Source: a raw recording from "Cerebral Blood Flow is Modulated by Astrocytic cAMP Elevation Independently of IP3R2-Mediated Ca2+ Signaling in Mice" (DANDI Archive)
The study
Astrocytes wrap the brain's blood vessels. The authors ask whether raising cAMP in mouse cortical astrocytes changes vessel diameter, and whether calcium release through IP3R2 is needed. bPAC, a bacterial enzyme that makes cAMP under blue light, is expressed in astrocytes by AAV. Controls, IP3R2 knockouts, startle and whisker stimulation serve as comparisons.

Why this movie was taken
It is one of many astrocyte calcium recordings with a blue-light pulse, in bPAC and control mice; it was not chosen for what it shows and may be uneventful. Male C57BL/6J bPAC mouse, about 10 weeks, ketamine-xylazine anaesthesia; somatosensory cortex from above, one-photon macroscope (560 nm excitation). Left: fluorescence of a red astrocytic calcium indicator, brighter as calcium rises; vessels are dark, single cells unresolved. Right: smoothed brightness change from the first 14 s (mid-grey none, white brighter, black dimmer; wide range, ±67.1%). Blue light is on at 14.2-15.2 s; the even flash then is light leak. Blood volume, movement and bleaching also alter brightness; none is corrected. Excerpt of 0-89.4 s (raw frames 255-704 of 1600, 5 Hz, three averaged, 0.6 s per frame). Scale unknown; the picture may be rotated or mirrored.

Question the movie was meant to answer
Does astrocyte calcium fluorescence change after the blue-light pulse in a bPAC mouse, and if so in which direction, when and where?

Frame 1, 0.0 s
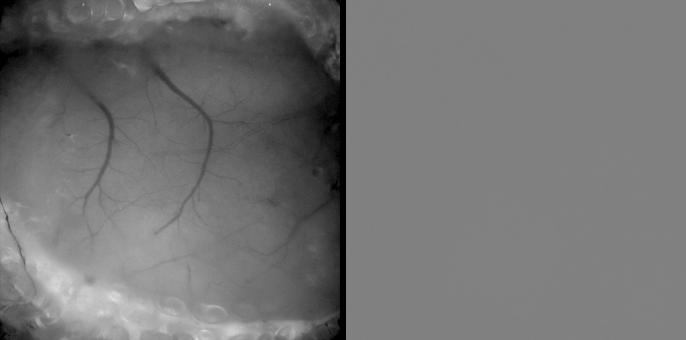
The astrocytes of the anaesthetised mouse's somatosensory cortex sit at rest here, their calcium indicator giving a steady diffuse glow summed over many unresolved cells and their fine processes. Blood shows up against that glow because haemoglobin absorbs strongly near 560 nm, so two large surface vessels and their finer branches stand out dark; nothing in this frame settles whether they are arteries or veins. The very bright tissue along the window's edges is probably bone or cement autofluorescence, so uneven brightness cannot be read as uneven calcium.

Astrocytes wrap vessels with endfeet, and in other work their calcium rises largely through IP3R2, which releases it from the endoplasmic reticulum when Gq-coupled receptors, such as those for noradrenaline, make IP3. Ketamine-xylazine is known to suppress much of that spontaneous activity, so a quiet baseline is expected. The blue pulse at 14.2 s will make bPAC convert ATP to cAMP inside these cells, asking whether cAMP alone changes their calcium, and whether any change is up or down.

For now the change map is uniformly mid-grey, so calcium sits at its baseline level. That baseline is the average of these first 14 s, so a constant raised level would be invisible, but a large transient would still stand out from it.

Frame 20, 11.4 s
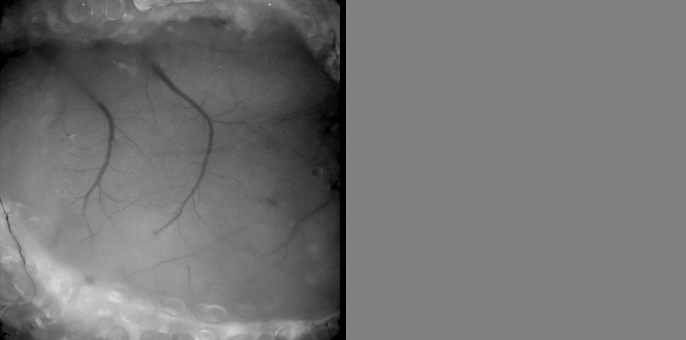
The astrocytes stay at rest through these 11 s before the blue pulse. The change map remains uniformly mid-grey, every region staying within about half a percent of its average, with no spreading wave, local hot spot or steady climb or fall, and the surface vessels keep the same course and apparent width.

The quiet fits ketamine-xylazine, which is known to suppress spontaneous astrocyte calcium activity, though this movie has no awake comparison. It does not show that the cells are silent: the map's range is wide, and small or unsynchronised events in single endfeet or fine processes would be lost in the summed glow. What it does establish is that no large, network-wide calcium event, and no obvious bleaching or blood-volume drift, is under way before bPAC is activated.

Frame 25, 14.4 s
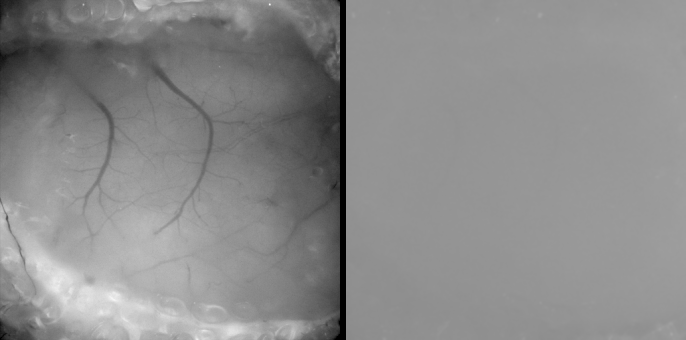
The astrocytes are now under blue light, so bPAC has probably begun converting their ATP to cAMP, but no calcium response can be read yet. They showed no clear change up to the pulse, then the whole field stepped up at 14.4 s by roughly a tenth of baseline. That step is best explained as light leak: it coincides with the pulse, has no starting point or spreading front, and lifts the bone or cement margins, which probably hold few or no astrocytes, along with the cortex. The vessels keep their course and apparent width.

A calcium rise hidden beneath the leak cannot be excluded. In neurons, cAMP-gated current driven by a brief flash to bPAC takes about 10 s to halve (PMC8522238), so cAMP should outlast this pulse, and any calcium effect should be judged once the light is off. Even then, blue light can directly brighten some red calcium indicators, such as R-GECO1, for about a second (PMC3586699), so a short-lived residue would not by itself show calcium release.

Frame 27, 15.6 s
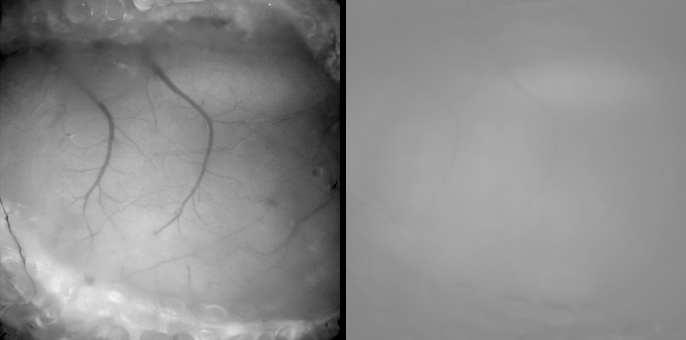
The astrocytes' calcium begins to rise within about a second of light onset. By 15.0 s the margins have lost about a third of their flash while central cortex keeps nearly all of its 11%, so a few percent there already exceeds the leak. At 15.6 s, with the light off, the indicator is up by about 22% centrally and 19-21% in an elongated patch beside the upper part of one large vessel, which stands out because its immediate surroundings respond less. Cortex beyond that vessel reaches only 14% and the bone or cement margins 5-6%, and the large vessels show as lines of weaker change, so this signal belongs mainly to the tissue.

Rising cAMP may be promoting release from internal stores; in other cells PKA is known to enhance IP3R2 opening (PMC5471599), but the route cannot be seen here. Direct photoactivation of the indicator is unlikely as the whole cause, because the signal grows after light-off, and a control mouse given the same pulse was back at baseline by this time.

The vessels keep their apparent width, giving no sign that altered blood volume explains the brightening. Centre and patch rise together, with no travelling front between them.

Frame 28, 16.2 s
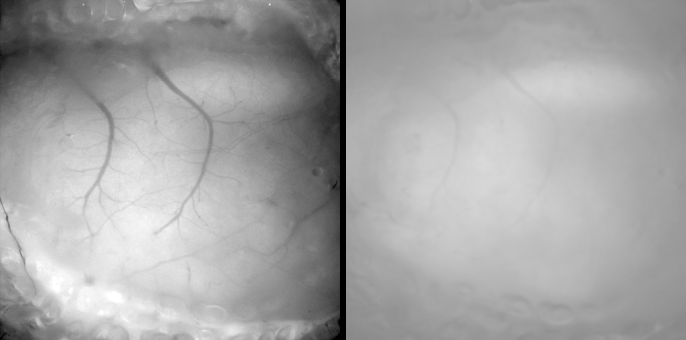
The astrocytes' calcium is now climbing fast and across most of the exposed cortex. Within 0.6 s the indicator's rise doubles, from about 22% to 44% above baseline centrally and to about 40% in the elongated patch beside the upper vessel. Growth a full second after light-off makes leak or direct indicator photoactivation a poor main explanation.

The same pattern strengthens in place: patch, centre and the weaker cortex beyond the larger vessel, now at 28%, keep almost the same proportions. The cells therefore probably respond to a shared trigger instead of relaying a wave. Each cell's own bPAC-made cAMP could be that trigger, with calcium then feeding back on store channels such as IP3R2 to give this steepness. A light-evoked startle releasing noradrenaline could also act broadly, but xylazine is known to suppress that system, and a control mouse given the same pulse showed no such rise. The uneven amplitude may reflect uneven bPAC or indicator expression.

The margins brighten less, by about 13%, probably from scattered tissue fluorescence. The vessels show no clear change in width, so no vascular response is evident yet.

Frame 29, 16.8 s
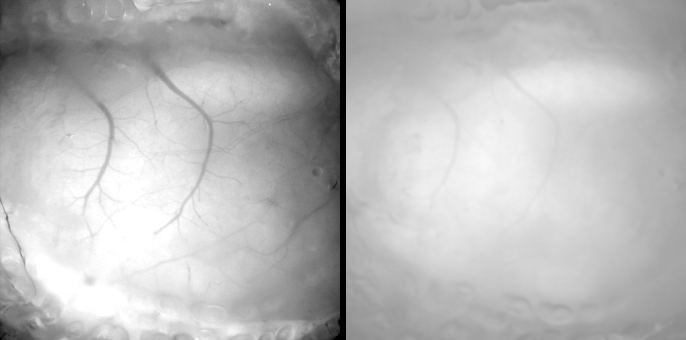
The astrocytes' calcium is still climbing across the exposed cortex, but the climb has begun to slow. Their indicator goes from 44% to nearly 60% above baseline centrally in 0.6 s, a gain of 15 points against 22 in the previous step. The elongated patch beside the upper vessel slows in step, from about 40% to 53-56%, and stays a little below the centre. Its edges look sharp because the tissue bordering it responds less, so the patch probably reflects stronger bPAC or indicator expression, or clearer optical access, more than different timing.

Slowing is expected as pumping into the ER and out of the cell rises with calcium and store channels begin to inactivate, though partial indicator saturation could flatten the curve too. The cortex beyond the larger vessel rises in proportion to the rest, to 39%, and no sharp front crosses it, which still favours a shared trigger. cAMP remains the leading candidate.

The large vessels show no clear change in width, so calcium is rising before any resolvable vascular response.

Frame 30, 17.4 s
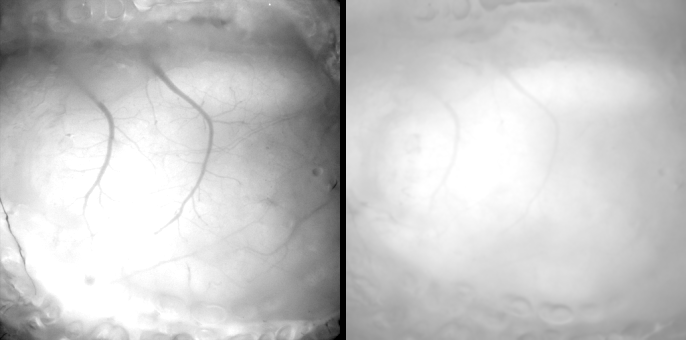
The astrocytes' calcium is still rising but slows further, and central cells, between and around the two large vessels, reach the top of the map's range. They go from nearly 60% to about 67% above baseline, while the elongated patch beside the upper larger vessel gains a similar 7 points, to about 60-63%. The two populations thus decelerate together, as expected if pumping back into the ER and out of the cell is beginning to balance release in all of them at once.

The cortex beyond the larger vessel also rises, to about 46%, but remains weaker, without a sharp advancing edge. Its share of the central signal has changed little, so a shared trigger acting with local differences in strength fits best. cAMP remains a likely trigger.

The larger vessels show no clear change in width. Fine branches fade because the brightened tissue saturates the display, so their loss is not evidence of constriction, and the true central peak may be hidden from here on.

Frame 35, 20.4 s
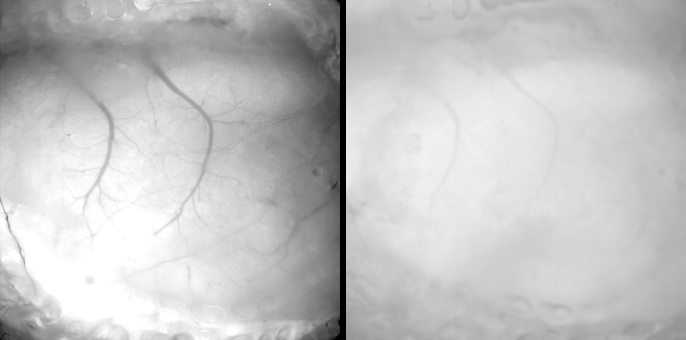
The astrocytes' calcium passes its peak at about 18-18.6 s, nearly 4 s after light onset, and starts to fall, though it stays well above baseline. The most responsive central cells hold at the map's ceiling until about 18.6 s, so their true peak is hidden, then drop to about 55% by 20.4 s. The elongated patch peaks with them at 18.0 s and declines to about 50%, while cells around the smaller vessel peak nearer 18.6 s and are now the brightest, at about 57%. Cortex beyond the larger vessel peaks at about 50% and falls only to 44%, so the response becomes more even. These staggered peaks fit local differences in timing, without a resolved front.

Clearance into the ER and out of the cell now probably exceeds release, perhaps because store channels are inactivating or stores are partly depleted. bPAC is known to outlast its light, so cAMP may still be high, and calcium need not track it.

The large vessels show no clear widening. Subtle dilation or added blood volume could still contribute to the dimming; the fine branches reappear mainly because the tissue is no longer saturated.

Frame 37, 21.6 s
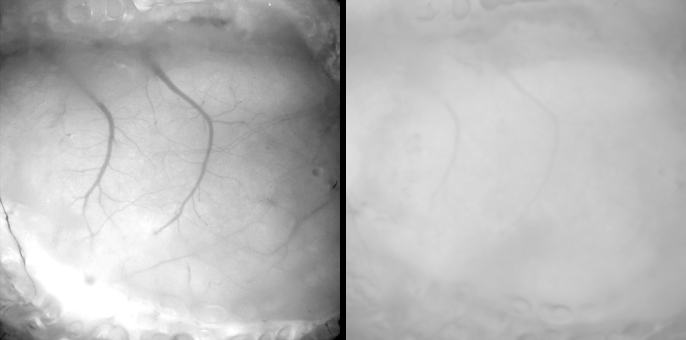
The astrocytes' calcium is now falling faster and across most of the exposed cortex. In 1.2 s the central indicator signal drops from roughly 55% to 44% above baseline, with similarly large losses around the smaller vessel, where cells are still brightest at about 47%. Cortex beyond the larger vessel, which rose less, loses less, so the populations are converging.

Tissue that rose highest falls most, as expected if SERCA and plasma-membrane pumps work harder at high calcium while store release wanes. The indicator's own unbinding may slow the apparent fall. The elongated patch, now at about 41%, fades almost in proportion to the centre. Cortex below the smaller vessel, however, never rose as high yet now nearly matches the centre at 43%, so local clearance or continuing release probably differs there.

The decline comes without a resolved retreating front, and the large vessels show no clear change in width. Unresolved blood-volume gain could add to the dimming, but nothing here shows it. Calcium remains far above rest about 6 s after light-off.

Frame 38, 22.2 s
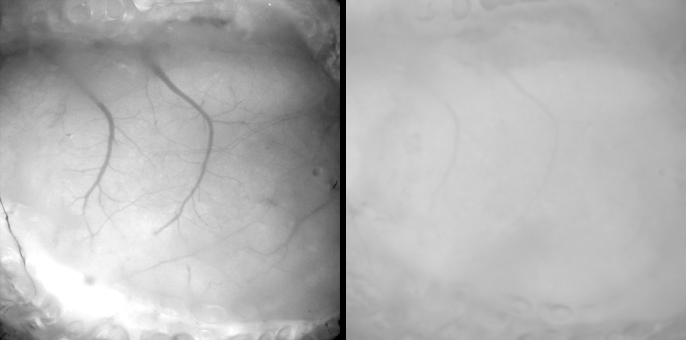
The astrocytes keep clearing calcium across the exposed cortex at much the same pace as in the previous step. In 0.6 s, the central indicator signal falls from about 44% to roughly 40% above baseline, with no sign yet of levelling off. A simple exponential decay would slow only slightly over so short an interval, so this step cannot separate waning store release from steady pumping into the ER and out of the cell; both probably contribute.

The fall is broad but not quite parallel. Central cells lose about a ninth of their signal in this step, while those below the smaller vessel lose only a twelfth and now match the centre. Cells around the smaller vessel stay brightest, and those beyond the larger vessel, at 33%, dimmest. No retreating front appears, which again suits many cells recovering from a shared trigger at locally different speeds.

The large vessels keep their apparent width, and their weak lines in the change map gain no dark borders of the kind a clear dilation should produce. Smaller diameter changes, or added blood in unresolved capillaries, remain possible.

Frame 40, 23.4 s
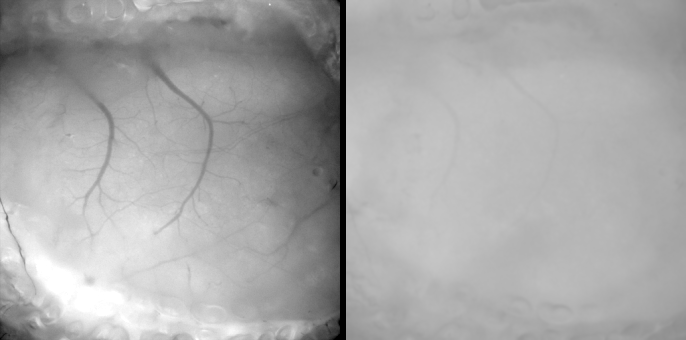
The astrocytes are still clearing calcium across the exposed cortex, slightly more slowly than before. Central indicator signal falls from roughly 40% to about 31% above baseline over 1.2 s, in two similar steps. Slowing is expected as SERCA and plasma-membrane pumps work at lower calcium, but a difference this small cannot distinguish it from lingering store release or the indicator's own slow unbinding.

The cortex is also becoming more uniform, and the ranking has changed. Cells around and below the smaller vessel, at about 34%, now stand above the centre, while those beyond the larger vessel are at 27%. The cells below the smaller vessel have lost the smallest fraction, so they probably clear calcium more slowly or go on releasing it longer. The recovery still lacks a retreating front.

The large vessels' lines in the change map fade along with the surrounding tissue signal. Dilation should instead have kept or darkened them, so their fading fits falling calcium in the tissue around vessels of little-changed width. About 8 s after light-off, calcium remains well above rest, so full recovery, or an undershoot, is still to be seen.

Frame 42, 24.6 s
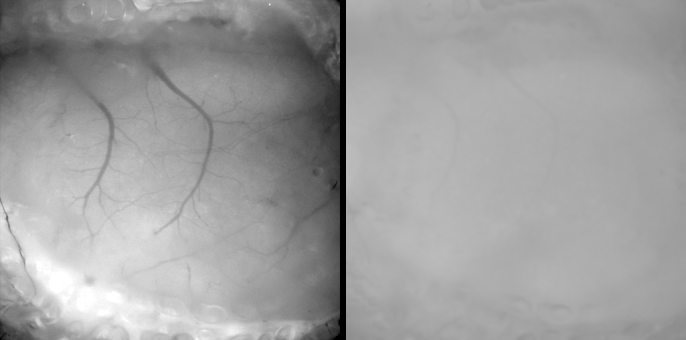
The astrocytes go on clearing calcium across the exposed cortex, and the fall is now gently decelerating. The central indicator signal drops from about 31% to 25% above baseline in two similar steps, a smaller loss than in the preceding 1.2 s. Since 21.6 s the central signal has shrunk by a fairly constant fraction per second, with a time constant of about 5.3 s. That suits pumps whose rate scales with calcium while store release dwindles, although slow indicator unbinding or weak lingering release could set the same pace.

The populations do not all keep this pace. The patch beside the upper larger vessel and the cortex beyond it recover much like the centre, but cells below the smaller vessel, at about 29%, have a time constant nearer 7 s and are now the brightest. Slower extrusion, a longer release or a deeper signal source could explain them; no second rise or retreating front appears. If bPAC still keeps cAMP high, as its known persistence would allow, that cAMP is not sustaining calcium at its peak.

The large vessels keep their apparent width and branching, so the decline needs no dilation to explain it, though a small blood-volume contribution remains possible.

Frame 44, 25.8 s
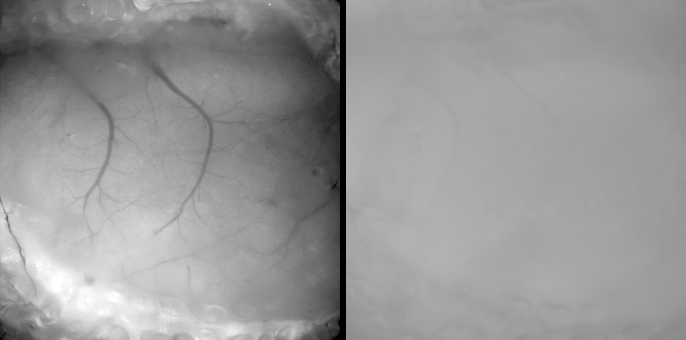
The astrocytes are still bringing calcium down toward rest, but the fall is beginning to slow below a simple exponential. Over 1.2 s the central indicator signal falls from roughly 25% to 21% above baseline, a little less than the earlier 5.3 s time constant predicts. Clearance by SERCA and plasma-membrane pumps probably continues; the slight flattening could mean weak store release driven by lingering cAMP, or pumps working less hard at lower calcium.

The fall is again broad and without a front. Cells below the smaller vessel, at 25%, slow most and stay above those beyond the larger one, at 17%. That difference could reflect slower local clearance or continuing release, and less simply uneven indicator expression, which should scale the signal without changing its rate.

The larger vessel's line in the change map has almost vanished along its lower course, as expected when the surrounding tissue signal shrinks around a vessel of unchanged width. No dilation is resolved, though calcium-dependent vascular effects below this resolution remain possible.

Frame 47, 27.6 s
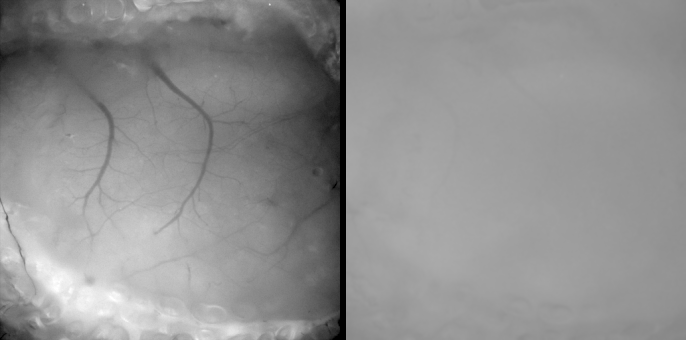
The astrocytes' recovery now clearly slows. Over 1.8 s the central indicator signal falls from about 21% to 17% above baseline, whereas the earlier 5.3 s time constant would have left 15%; the effective time constant has lengthened to about 8 s. One rate no longer describes recovery some 12 s after light-off, although no late release event appears. Weak residual store release would do this, and so would pumps or indicator that recover slowly at low calcium.

Regional differences are small in absolute size but large relative to what remains: cells below the smaller vessel keep 21%, those beyond the larger vessel only 13%, with the patch beside its upper part at 15%. The cortex beyond the larger vessel still falls fastest, so the slow component is weaker there. No retreating front appears.

The large vessels keep their apparent width, and their lines in the change map are almost gone, so no dilation is resolved. As the remaining signal shrinks, bleaching or added blood volume becomes a larger concern, and a later dip below baseline would not by itself prove that calcium had fallen below rest.

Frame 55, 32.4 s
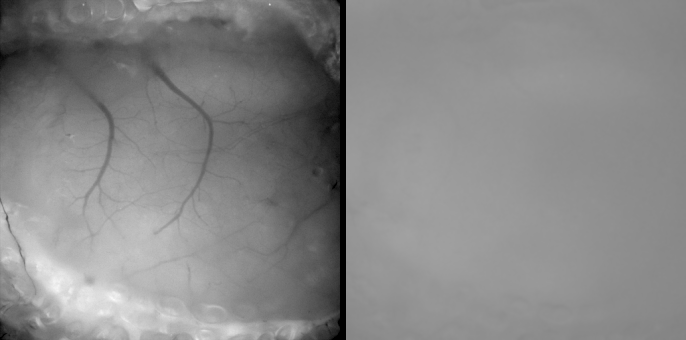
The astrocytes have brought calcium most of the way back to rest, but they now recover on a slow course. Over 4.8 s the central indicator signal falls from about 17% to 12.6% above baseline, well above the roughly 7% that the early 5.3 s time constant predicts. Cortex beyond the larger vessel is nearest to baseline, at about 8%, the patch beside its upper part is at 10-11%, and tissue around and below the smaller vessel stays highest, at 14-16%.

The slow tail could come from weak residual store release, perhaps sustained by lingering cAMP, or from slower clearance or indicator unbinding at low calcium. The bone or cement margins still read 7-8% too, so part of it may be scattered light or a change in illumination or blood volume.

No second rise or retreating front appears. The large vessels keep their apparent width and their lines in the change map have essentially gone, so no dilation is resolved.

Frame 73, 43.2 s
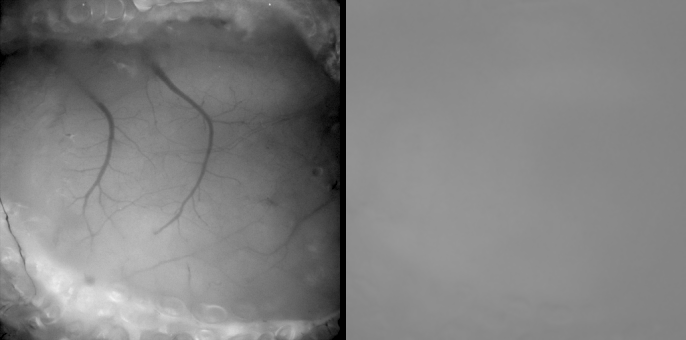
The astrocytes now settle slowly toward rest instead of completing the fast recovery. Over 10.8 s the central indicator signal eases from about 12.6% to 9% above baseline, whereas the early 5.3 s time constant would have left under 2%. It slides at a nearly steady third of a percent per second, which establishes a separate slow tail but leaves its origin open.

Lingering cAMP could be sustaining weak store release, or pumps and the indicator may simply recover slowly at low calcium. A small drift in illumination or lower blood volume could also add to the tail, especially as the margins still read 3-4% above baseline and are drifting down at a similar rate.

The patch beside the upper larger vessel is down to 6-7%, and cortex beyond that vessel to about 5%, while tissue below the smaller vessel keeps nearly 12%, so the residue remains regional. The cells show no second rise and no undershoot some 28 s after light-off. The large vessels keep their apparent width, so no delayed vascular response is resolved.

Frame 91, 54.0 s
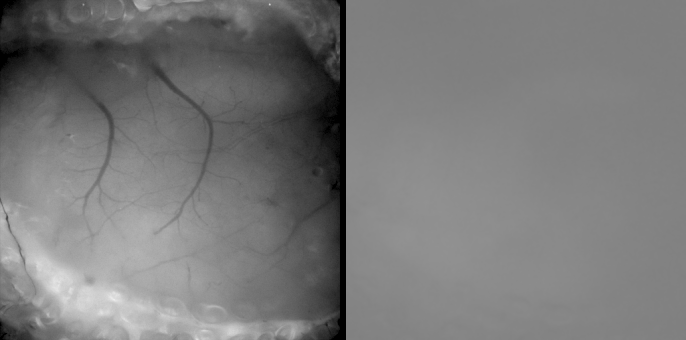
The astrocytes' slow recovery continues without levelling off, the central indicator signal easing from 9% to about 5.4% above baseline over 10.8 s. The patch beside the upper larger vessel and the cortex between the vessels' upper parts fall faster and lie within 2% of rest. Cortex beyond the larger vessel is at about 3%, and tissue below the smaller vessel keeps the most residue, about 8%.

The tail is therefore fading, so any weak release sustained by lingering cAMP is not holding calcium at a fixed raised level. Decaying cAMP, slow clearance and slow indicator recovery could all produce this. The upper margin also drifts down, to about 1% below baseline, and the cortex nearest it falls fastest. This suggests that part of the tail is a drift in illumination, scattered light or blood volume graded across the field, and weakens the case for reading all of it as calcium.

The cells show no second rise and no clear undershoot almost 39 s after light-off, and the large vessels keep their apparent width, so no late vascular response is resolved.

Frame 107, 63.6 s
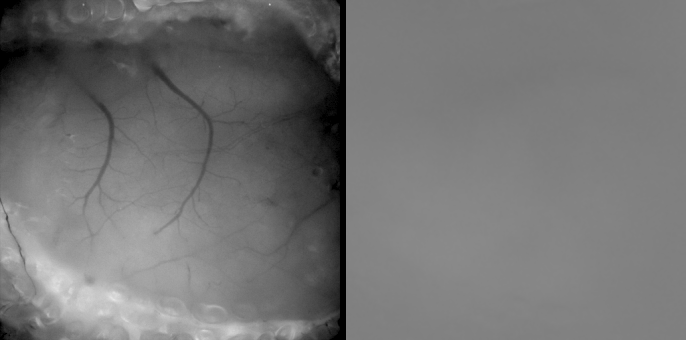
The astrocytes have now returned most of their calcium to rest, about 48 s after light-off. The central indicator signal slips from 5.4% to about 2% above baseline over 9.6 s, and tissue below the smaller vessel keeps the last clear excess, near 5%. No sustained calcium plateau remains, whatever the cells' cAMP level, which this indicator does not report.

Cortex around the upper parts of both vessels crosses baseline at about 58 s and now reads 2-2.5% below it. The cells there could be undershooting, with pumps briefly outpacing leak from partly depleted stores. However, the upper margin, which probably holds few or no astrocytes, went below baseline first, at about 53 s, and is now at least as far down, near 3%. A drift in illumination or added blood at that end of the field therefore explains the dip better so far than a response of the cells.

The large vessels keep their apparent width, giving no sign of a delayed vascular response, and no second calcium rise appears.

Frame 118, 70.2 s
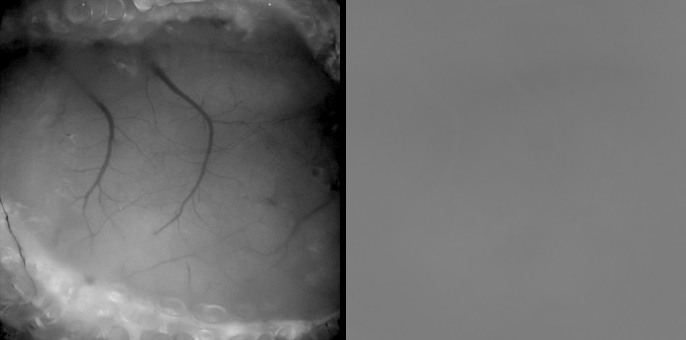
The astrocytes have lost nearly all the excess of their calcium signal, and most of the tissue now reads below its starting level, about 55 s after light-off. Over 6.6 s the central signal crosses baseline, near 68 s, and reaches about 2% below it; only tissue below the smaller vessel stays marginally above. The band of cortex around the upper parts of both vessels deepens to about 5.5% below.

That band has now passed the upper margin, which has slowed at about 4% below. Along the upper courses of both large vessels, faint lines look half a percent to one percent less dimmed than the tissue beside them, mirroring their weaker brightening during the rise. A purely even loss of illumination would dim both by the same fraction, so some of the dip probably belongs to the tissue: a calcium undershoot, indicator bleaching or added capillary blood. Slight vessel narrowing or movement could also draw such lines, and the margin's own dimming still makes drift a likely contributor.

The large vessels keep their apparent width, so no delayed dilation is resolved, and no second calcium rise appears.

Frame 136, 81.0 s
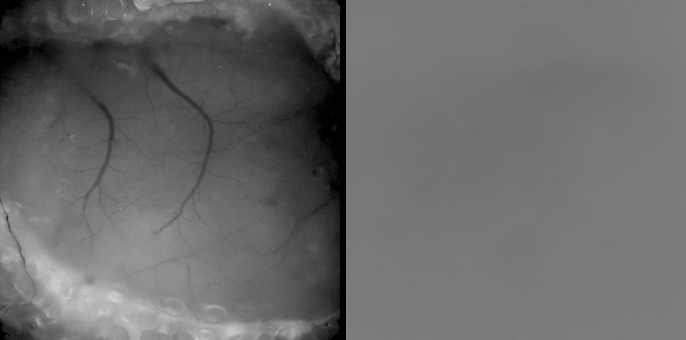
The astrocytes' calcium signal now reads below its starting level over the whole exposed cortex, almost 66 s after light-off. Over 10.8 s the dip deepens to 7-8% below baseline around the upper parts of both vessels and around the smaller vessel. Central cortex catches up, from about 2% to nearly 7% below, and tissue below the smaller vessel, where the last excess had lingered, is at 4%.

The upper margin has stopped dimming, at about 4% below, while the cortex has gone on, and the vessels' courses show as faint, less dimmed lines. This strengthens the case that a tissue-specific change adds to any illumination drift. The astrocytes could be undershooting, with continued pumping and partly depleted stores lowering resting calcium, possibly under lingering cAMP. Bleaching at the slow rate seen before the pulse would account for only about 1%, though the bright, calcium-bound indicator may have bleached faster during the rise. More capillary blood would look similar.

The large vessels keep their apparent width, so no delayed dilation is resolved, and no second calcium rise appears.

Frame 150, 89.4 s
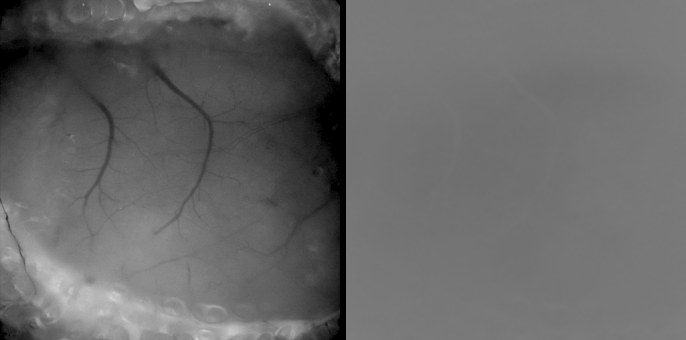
The astrocytes' signal stays below its starting level almost 75 s after light-off, and its decline is ending. Over 8.4 s central cortex sinks from about 7% to 8% below baseline at a slowing rate, while cortex around the upper parts of both vessels has levelled at about 7.5% below. The bone or cement margins read about 3.5% below. Both vessels show as faint, less dimmed lines along much of their courses, an inverse of their weaker brightening during the rise. That fits a loss mainly from the indicator-bearing tissue, through a calcium undershoot or indicator bleaching. More capillary blood would also dim tissue, and slight vessel narrowing could draw the lines, although no change in width is resolved.

No recovery from an undershoot is seen yet, and steady bleaching at the pre-pulse rate is too slow to explain the whole dip. The firm result is the large, broad calcium rise soon after the pulse, peaking near 18 s and largely cleared within a minute. bPAC-made cAMP is its likely trigger: a control mouse given the same pulse showed only the leak and then stayed within about 2.5% of baseline. IP3R2-knockout recordings are needed to establish the store-release route.

